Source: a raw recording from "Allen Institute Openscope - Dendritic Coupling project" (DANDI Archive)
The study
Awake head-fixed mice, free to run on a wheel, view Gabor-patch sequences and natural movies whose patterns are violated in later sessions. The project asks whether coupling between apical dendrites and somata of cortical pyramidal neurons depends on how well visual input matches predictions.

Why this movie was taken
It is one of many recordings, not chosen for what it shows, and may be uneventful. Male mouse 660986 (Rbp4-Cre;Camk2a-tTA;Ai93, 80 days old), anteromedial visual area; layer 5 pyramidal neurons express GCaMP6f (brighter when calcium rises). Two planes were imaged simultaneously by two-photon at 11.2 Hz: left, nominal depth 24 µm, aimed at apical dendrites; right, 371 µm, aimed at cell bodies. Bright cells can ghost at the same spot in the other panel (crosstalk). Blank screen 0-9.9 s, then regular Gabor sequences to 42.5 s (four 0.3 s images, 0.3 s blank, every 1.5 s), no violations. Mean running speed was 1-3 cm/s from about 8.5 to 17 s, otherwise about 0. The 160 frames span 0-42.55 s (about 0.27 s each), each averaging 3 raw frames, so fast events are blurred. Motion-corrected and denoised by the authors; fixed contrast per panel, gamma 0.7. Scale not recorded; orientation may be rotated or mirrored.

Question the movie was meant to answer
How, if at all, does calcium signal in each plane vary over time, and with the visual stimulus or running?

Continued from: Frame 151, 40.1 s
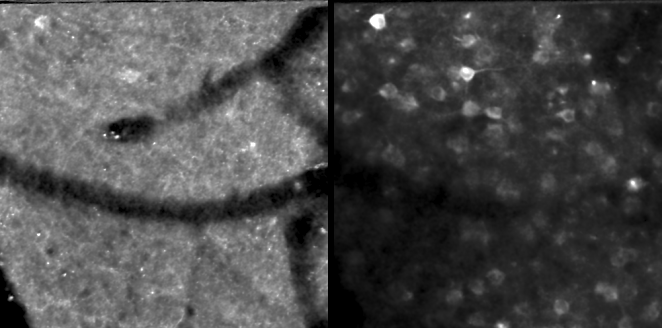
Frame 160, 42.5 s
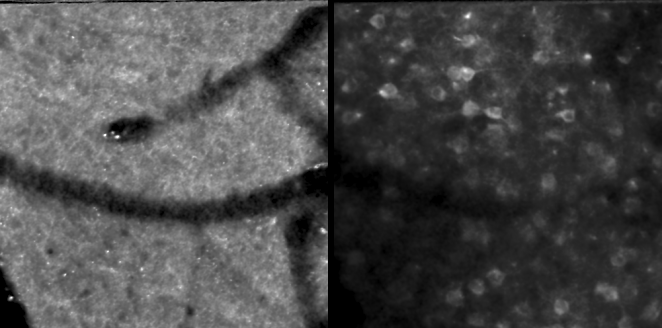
Layer 5 mostly clears calcium after the preceding burst of activity, and then one more neuron fires strongly. The right-hand soma and its ghost in the vessel shadow reach their peak at 40.4 s and then fade together. The upper-left cell that saturated at 27.0 s gives a brief, weaker transient in the same frame. The upper-left soma filled at 40.1 s dims through 40.9 s and is a ring by 41.7 s. The cell above the central pair declines more slowly: its lateral process is still visible at 41.2 s but no longer distinct at 42.5 s, so residual spiking may have prolonged its tail.

A soma well left of the pair is at its resting level at 41.2 s, saturates by 41.7 s and has lost most of its rise by 42.5 s, as expected from a short burst. The tuft patch above it is probably crosstalk, and layer 1 shows no clear branch event. A smaller neighbour rises briefly at 42.3 s.

The expected 41.4 s onset precedes the large burst, so visual drive is possible for that cell, but its earlier bursts fell at various points of the cycle and on the blank screen. With most neurons unresponsive, the recording still shows sparse, changing activity rather than reliable population locking to the stimulus.

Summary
Layer 5 pyramidal neurons fire action potentials at the soma and extend apical tufts into layer 1. GCaMP6f reports the calcium that spikes or dendritic events admit there. Throughout, neurons took turns firing in apparent bursts. Single somata flared on the blank screen (1.9, 2.1, 3.2 s), one staying active from 6.7 s on. As running began, several cells rose together (9.1 s), and a branching layer 1 event and the uppermost soma rose in step (9.1-9.6 s). Over the same second the diffuse signal climbed in both planes; it stayed about a fifth higher through the run, peaked near 30% at 12.8 and 14.7 s, and fell to about 4% by 19 s. During Gabor sequences, layer 1 had brief branch episodes (12.8, 14.5-15.0, 17.1-17.4, 18.2, 19.5, 21.4 s), then almost none until late. Strong somatic bursts continued (21.4, 27.0, 36.7-36.9 s), with little somatic firing from 29.5 to 33 s except one top-edge cell (31.9 s). Two cells burst at 38.3-38.8 s with upper-left branches, and a wider layer 1 network lit up at 39.6 s, clearing by 40.1 s. One last large burst peaked near 41.7 s. Round tuft-plane patches directly above bright somata were mainly crosstalk.

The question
Partly answered. Somata show sparse, mostly asynchronous transients, from under a second to about 3 s; layer 1 shows rarer branch events; and the diffuse signal of the two planes moves together. No rhythm at the 1.5 s stimulus period appeared in either plane's pooled signal, although modulation below about 5% would have been missed, as would weak or cell-specific responses. Activity was higher during the single run: about 25 somatic transients between 8.5 and 17 s, against 8 in the preceding 8.5 s. But 20 occurred in the last 8.5 s at rest, and the diffuse signal also rose at rest (30.8, 38.5-39.9 s), so running is one possible drive, not a requirement. The same mouse in another session also had a higher tuft-plane signal when running; another mouse did not. In primary visual cortex, locomotion raises layer 5 tuft calcium without changing soma-tuft coupling (PMC6974354). A focus change could contribute here, and the common rise of two planes that share crosstalk is not proof of coupling.

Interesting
First, the same upper-left layer 1 branches lit at 12.8 and 38.5-38.8 s and at no other clear time, matching the only two large bursts of one tapered soma. Of all imaged somata it fits them best, so they are probably its tuft. They also cleared before that soma (13.4, 39.1 s), whereas a thick branch outlasted its candidate soma at 17.4 s, which had peaked a frame earlier. Confidence is moderate for the tapered pairing, low for the others. Longer recordings with more repeats, or a traced trunk, would test it.

Second, many branches lit up together and cleared within about half a second (39.6-40.1 s). This could be shared tuft input or near-synchronous bursts in several neurons; some processes could be axons. Confidence is high that the event occurred, low on its cause. Faster imaging with layer 1 input silenced or tuft inhibition altered would help.

Third, some strong somatic bursts lacked a clear tuft event (27.0, 41.7 s). In sparsely labelled layer 5 cells nearly all tuft events had a somatic partner, while about 40% of somatic events faded on the way to the tuft (PMC6974354), so failed back-propagation is plausible; inhibition, or a tuft outside the field, would look the same. Confidence is low. Volumetric imaging of traced neurons, free of crosstalk, would decide.

